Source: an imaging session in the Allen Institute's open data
# Over an hour of flashing pictures, VIP cells answer ever more strongly to a gap

A mouse sat almost motionless for an hour while photographs flashed in front of her. She had no task and earned no reward. Now and then a flash was left out. At first most VIP interneurons of her visual cortex barely registered these gaps. By the last quarter of the hour their response was about six times larger, although their response to a change of picture had stayed the same. When the pictures finally stopped, the cells became more active than they typically were during movement, and took about two minutes to settle.

The same cells were quietest during two pictures thought to be long familiar, and their preference for gaps or changes differed between cortical areas. All of this comes from one session in one mouse.

## The cells and the experiment

VIP cells, named for the vasoactive intestinal peptide they make, are inhibitory neurons concentrated in the upper layers of cortex. Their main targets are other inhibitory neurons, the somatostatin cells, which inhibit them in return. Somatostatin cells restrain pyramidal cells, so active VIP cells can free the principal neurons from inhibition. Other work shows that locomotion excites VIP cells and that most high-contrast patterns suppress them (Millman and colleagues, eLife, 2020).

Experience matters too. In mice trained to detect picture changes, novel pictures drive VIP cells. Familiar pictures suppress them, and their activity instead ramps up between flashes, especially when a flash is omitted (Garrett and colleagues, eLife, 2020). The present session may fall between those two states, because the mouse had seen this set of pictures in just one earlier session.

She was a six-month-old female, trained at the Allen Institute to lick for water when the picture changed, and had met omissions in seven earlier sessions. On this day the spout was withdrawn. Her VIP cells carried the calcium indicator GCaMP6f. Four areas were imaged together, each at two depths between 124 and 271 micrometres, about 11 times a second. They yielded 127 usable cells: 37 in primary visual cortex (V1), and 30, 24 and 36 in the lateromedial (LM), anterolateral (AL) and anteromedial (AM) areas.

One of eight pictures appeared for a quarter of a second, followed by half a second of grey. It typically repeated about twelve times before another took over. The hour held 357 changes and 205 omissions. Five minutes of grey came before and after, and a short repeated film ended the session. Responses below are percentage changes in fluorescence, an indirect measure of firing.

## Movement lifts nearly every cell

The mouse moved her wheel for only 9% of the hour, at a median of under 3 centimetres a second. Even this shuffling excited 124 of the 127 cells and suppressed none, raising fluorescence by 24% on average. Population activity followed pupil width with a correlation of 0.77, though only 0.3 while she sat still. This is the standard behaviour of VIP cells, usually attributed to arousal-related input such as acetylcholine.

Because movement is so powerful, the responses to pictures and gaps described below come from moments with no wheel movement for five seconds on either side. That leaves 155 omissions and 269 changes.

## The response to a gap grows through the hour

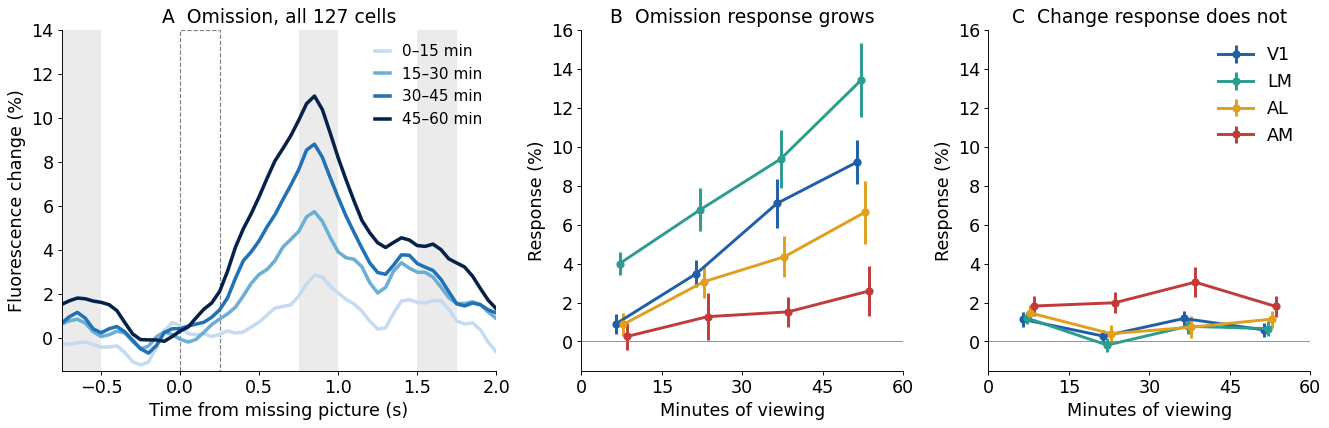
An omission excited 78 of the 127 cells and suppressed one. Activity climbed through the lengthened grey interval and fell soon after the next picture arrived. In panel A the grey bands are pictures and the dashed box is the missing one. Error bars and shaded margins in all figures are standard errors across events.

The climb grew steadily. Measured late in the gap and compared with an ordinary flash, it averaged 1.3%, 3.7%, 5.6% and 7.8% in the four quarters of the hour. The small starting value makes the ratio uncertain, with a plausible range of about threefold to sixteenfold, but the trend is firm (rank correlation with time 0.45, p < 0.001). Thirty-nine cells individually grew more responsive and none grew less so. The number of cells with a detectable response rose from 28 in the first quarter to 74 in the last.

LM cells responded from the start and went from 4.0% to 13.4%. V1 cells went from 0.9% to 9.2%, and AL cells from 0.9% to 6.7%. The rise in AM, from 0.3% to 2.6%, was not statistically secure. Within V1, the cells at 271 micrometres already responded in the first quarter, at 4.6%. Those at 171 micrometres began with no positive response and reached 8.3%.

The cells did not simply become brighter or more excitable. Their response to picture changes stayed flat, at 1.4% in the first quarter and 1.1% in the last. Their response to movement was smaller in the second half of the hour than in the first. The growth survived full subtraction of the glow from surrounding tissue, and omissions did not move the wheel or the brain. Omissions happened to be rarer later on, but those well separated from the previous one grew just as much, from 0.8% to 8.1%.

Arousal is the most serious rival, since the resting pupil widened by about 16% over the hour. When time and pupil width are weighed together, time keeps its whole effect, about 8 percentage points an hour, and pupil width adds nothing detectable. Omissions from the two half hours matched for pupil width still differed, at 3.3% against 6.5%, though only 35 pairs could be matched. A slow change of state could contribute.

One tempting explanation is that the pictures were becoming familiar, turning the cells from picture-driven to gap-driven. Two observations go against this. The newer pictures lost none of their power to drive the cells. The gap response also tripled after the two pictures the mouse already knew well, from 3.4% in the first half hour to 10.6% in the second. What accumulated seems tied to elapsed time, whether spent watching flashes or simply sitting under the microscope. A plausible guess is that excitation of VIP cells slowly builds up while each flash continues to hold them down through inhibition, so that only a gap reveals it.

## When the pictures stop, the cells stay active for minutes

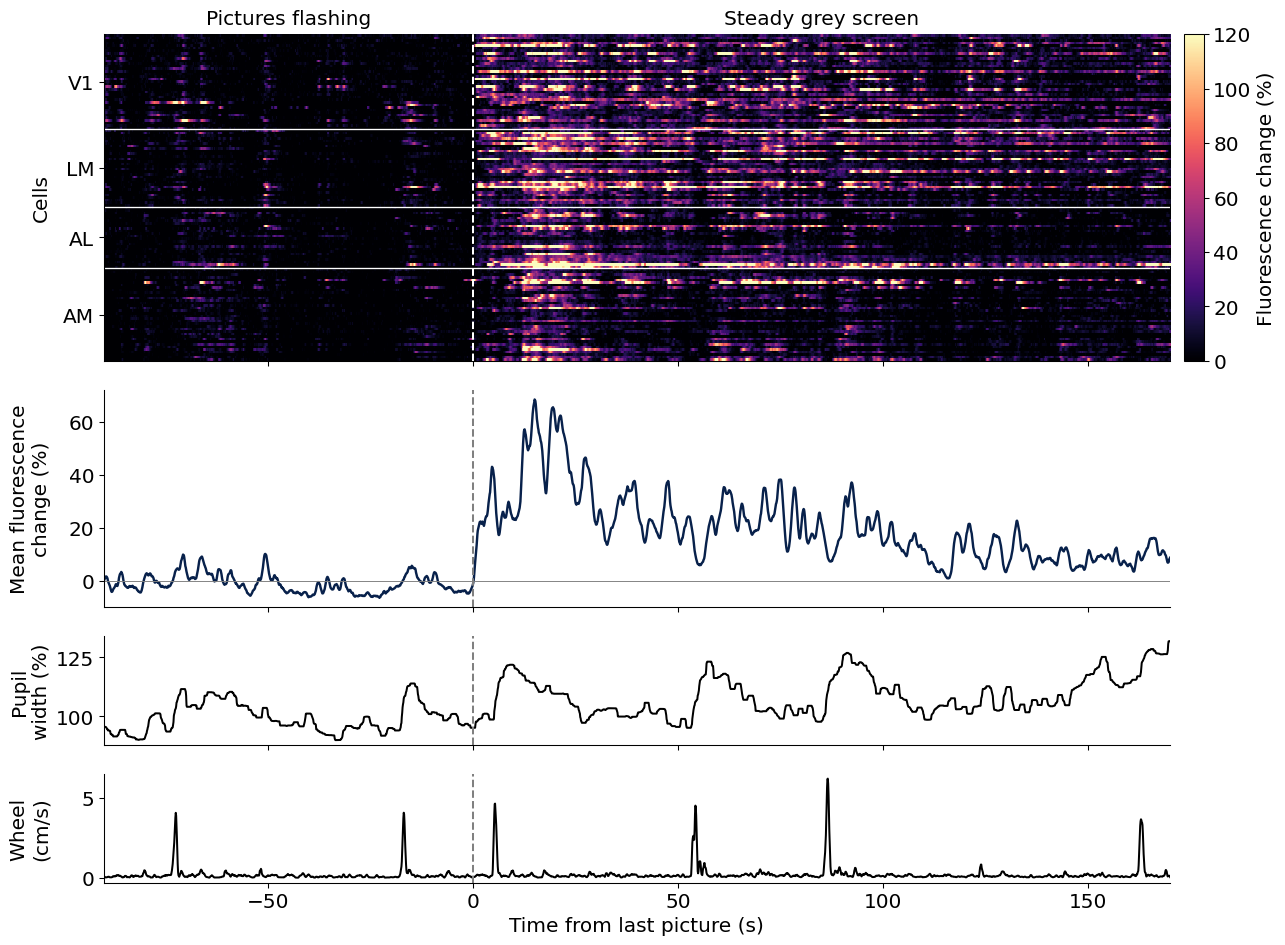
The end of the hour was in effect an omission that never ended. In the first five seconds, V1 cells rose 41% above their level during the last minutes of flashes, and LM cells rose 30%. AL cells rose 12% and AM cells only 5%. All four areas then joined a larger surge. Between 10 and 30 seconds the population averaged 46% above its earlier level, about twice the average effect of movement, and 111 cells were up by more than 10%. The activity came in waves a few seconds apart. It decayed with a time constant of roughly 40 seconds towards a plateau about 9% high.

The wheel was still throughout that peak. The mouse did twitch once, five seconds after the last picture, and her pupil widened by over 20%, but V1 and LM cells had risen before this. Twenty-three comparable twitches during the flashes were followed by an average rise of only 2%, and never more than 12%.

The two phases favoured different cells. In the first five seconds, a cell's rise followed its omission response (rank correlation 0.36) and was unrelated to its response to movement (0.03). At the later peak it followed the movement response (0.47) more than the omission response (0.25). The response to picture changes predicted little. The grey screen alone does not explain the surge, because the grey period before the hour held the cells only about 6% above their level in the first minutes of flashes. During the film, once the mouse had stopped walking, activity lay 3% below the late-flash level.

The first phase looks like release from sustained suppression. It fits electrical recordings in the same task, in which visual cortical neurons ramp straight through an omission without marking the moment the picture was due (Science Advances, 2025, PMC12094227). The later peak, which followed the twitch and favoured movement-sensitive cells, may add a wave of arousal to that release. The ending happened only once, so this division is tentative.

## The cells are quietest during two old pictures

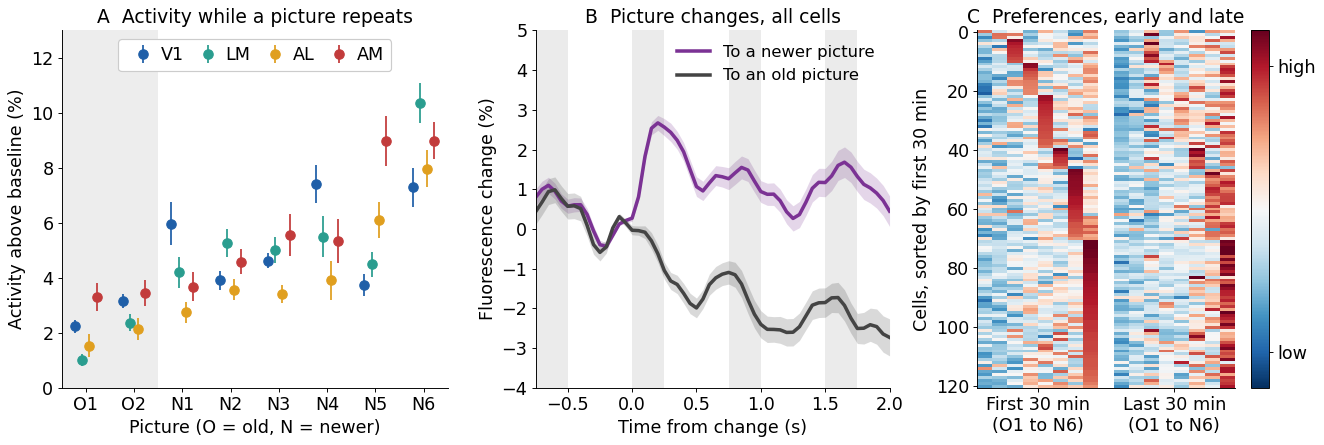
By the design of this picture set, two of its eight pictures are carried over from the set used in training. That identification rests on knowledge of the protocol, since the session's own records do not mark them. These two old pictures were the two weakest in every area (panel A), although in AM one newer picture was practically as weak. While an old picture repeated, the cells sat 2.5% above their resting baseline, against 5.6% for the newer pictures. In 123 of the 127 cells the newer pictures gave the higher average.

A change of picture was not in itself enough to excite the cells (panel B). A change to a newer picture raised fluorescence by 2.4%. A change to an old one lowered it by about 1%, probably as activity left by the preceding picture faded. The two responses parted about a tenth of a second after the picture appeared. Changes to newer pictures excited 57 cells more than a repeat did, while changes to old pictures excited none. Samples of newer changes matched in number to the old still revealed about 30 cells. Pupil width was the same for both kinds.

The distinction did not wear off with hundreds more showings of each picture. Old and newer pictures gave 2.3% and 4.9% in the first half hour, and 2.7% and 6.2% in the second.

AM cells alternated most clearly between the familiar and novel modes described in other work. Their firing, inferred from the calcium signal, favoured the flash with newer pictures and the grey interval with old ones. V1 cells fired mainly in the grey interval with both kinds, but about twice as much with newer ones.

Activity that shifts picture by picture favours a mechanism in picture-specific connections, such as weaker excitation or stronger somatostatin inhibition for well-learned pictures, over a general alertness to novelty. The caution is that there are only two old pictures. Any given pair would rank lowest by chance one time in 28, and all four areas saw the same pictures. The newer pictures also differed among themselves, from about 4% to 9%, by more than the two groups did. Visual content could be responsible.

## Picture preferences are shared and fairly stable

VIP cells were far from indifferent to which picture was showing. Activity depended on the picture in 121 cells, and in 117 after full subtraction of the surrounding glow. Their tastes overlapped heavily. One newer picture was the favourite of 55 of the 121, a second was the favourite of 24, and almost none favoured an old picture. The leading picture dominated LM, where it won 20 of 29 selective cells. V1 cells spread their favourites more evenly.

These preferences largely lasted (panel C). A cell's profile across the eight pictures correlated at a median of 0.80 between the two half hours. That is close to the 0.82 found between random halves of the session, and well above the 0.37 between different cells. The exact favourite was less secure. It stayed the same in 52% of cells, against 58% for random halves and 29% by chance, and the leading picture gained followers, from 50 cells to 69. Even so, population patterns from the first half hour identified the picture on 68% of single repeated flashes in the second, where guessing would give about 13%.

The code for pictures therefore held fairly steady while the gap response multiplied, which suggests that the two depend on different inputs. Each VIP cell probably pools many nearby pyramidal cells, inheriting both their common bias and a smaller bias of its own.

## LM favours gaps and AM favours changes

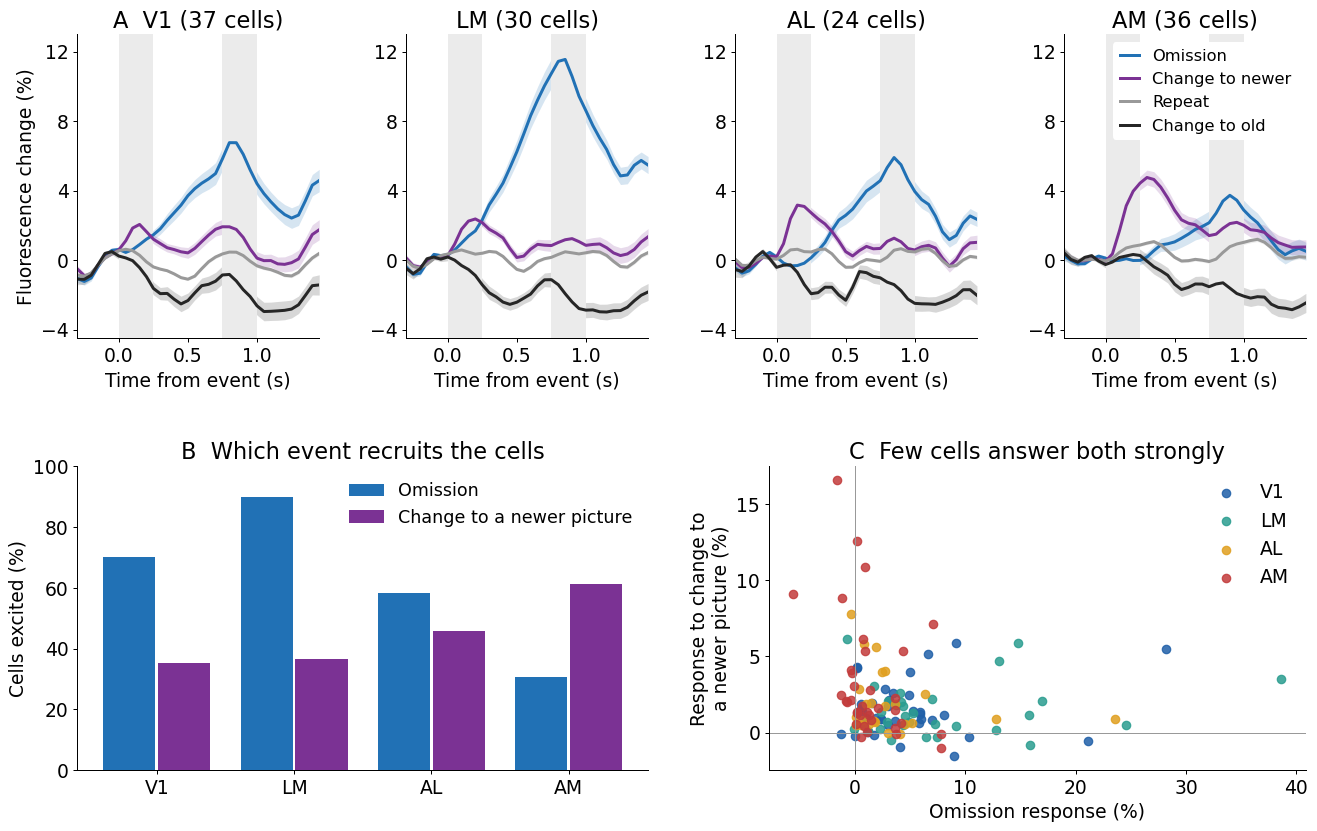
Omissions excited 90% of LM cells, 70% of V1 cells, 58% of AL cells and only 31% of AM cells. Changes to a newer picture leaned the other way, less steeply. They excited 37% of LM cells, 35% in V1, 46% in AL and 61% in AM. The mean omission response was 7.8% in LM and 1.3% in AM, while the response to such a change was 1.5% in LM and 3.3% in AM. The contrast held at both depths. With all eight pictures pooled, changes excited just 10% of LM cells against 47% in AM, partly because old pictures lowered LM more. In panel A, the first grey band is the picture that is absent on omission trials.

Single cells specialised only mildly. Of the 57 excited by a change to a newer picture, 29 also answered omissions, where independence would predict 35. Among V1 cells or among LM cells the two responses were unrelated, and few cells anywhere answered both strongly (panel C). These VIP cells evidently do not broadcast one all-purpose signal of surprise.

AM cells were capable of answering a gap. Their omission response was 4.0% when the missing picture was an old one (2.4% without two exceptionally large events), and 0.2% when it was a newer one. Part of that difference arises because old pictures leave the cells at a lower starting level. But inferred firing was also three to four times higher in gaps after old pictures, a difference not found in V1 or LM.

The 2020 study by Garrett and colleagues saw no major difference between V1 and AL, and those two areas were similar here as well. It did not include AM. One guess is that areas make the switch from novel to familiar at different speeds, so that on this second exposure V1 and LM had largely switched and AM had not. Another is that the imaged patch of AM looked at a different part of the pictures.

## V1 anticipates the flash, while AM follows it and adapts

During ordinary repeats, 83 cells followed the rhythm of the flashes. The median V1 cell peaked 0.05 seconds after picture onset and the median AM cell at 0.29 seconds. The V1 peak is too early to be a response to that picture. V1 cells climb during the grey and are cut off by the flash, whereas AM cells climb because of it. LM and AL had medians in between, at 0.17 and 0.20 seconds, but each mixed early and late cells, with about a third peaking as late as AM.

After a change to a newer picture, activity peaked at 0.15 seconds in V1, 0.20 in LM and AL, and about 0.33 in AM. Since the distinction between old and newer pictures appeared at about the same moment in all four areas, the late AM peak probably reflects longer-lasting excitation more than a slow relay.

Within a gap there was little sign of a sequence. Most of the 56 strongest responders reached half their peak between 0.3 and 0.6 seconds after the missing picture was due, and their order was only modestly repeatable (rank correlation about 0.4 between alternate omissions). Their median peak came at 0.8 seconds, just as the next picture arrived. They behave like cells riding a common ramp until something interrupts it.

Adaptation over seconds also differed by area. In AM, inferred firing on the second flash of a newer picture was about 60% lower than on the first, and it stayed at roughly half thereafter. V1 and LM showed no such drop, and their fluorescence held between 5.3% and 5.8% across twelve repeats. AM cells thus emphasise the arrival of a newer picture, perhaps because their excitatory inputs adapt quickly, while V1 and LM cells reflect its continued presence.

## What this suggests about the circuit

In this mouse, VIP activity combined influences with very different time courses. Movement lifted almost every cell. Individual pictures raised or lowered activity within about a tenth of a second, possibly according to experience gained in earlier sessions. Beneath both, the tendency to fire when the screen went blank grew over tens of minutes.

If these cells disinhibit pyramidal neurons as they do in other experiments, the cortex would be most receptive during newer pictures and, increasingly, during pauses in a monotonous stream. That remains a guess, since neither somatostatin nor pyramidal cells were recorded. The firmer lesson is that the omission response of these cells had no single size. It depended about as much on how long the mouse had been watching as on which area the cell lay in.

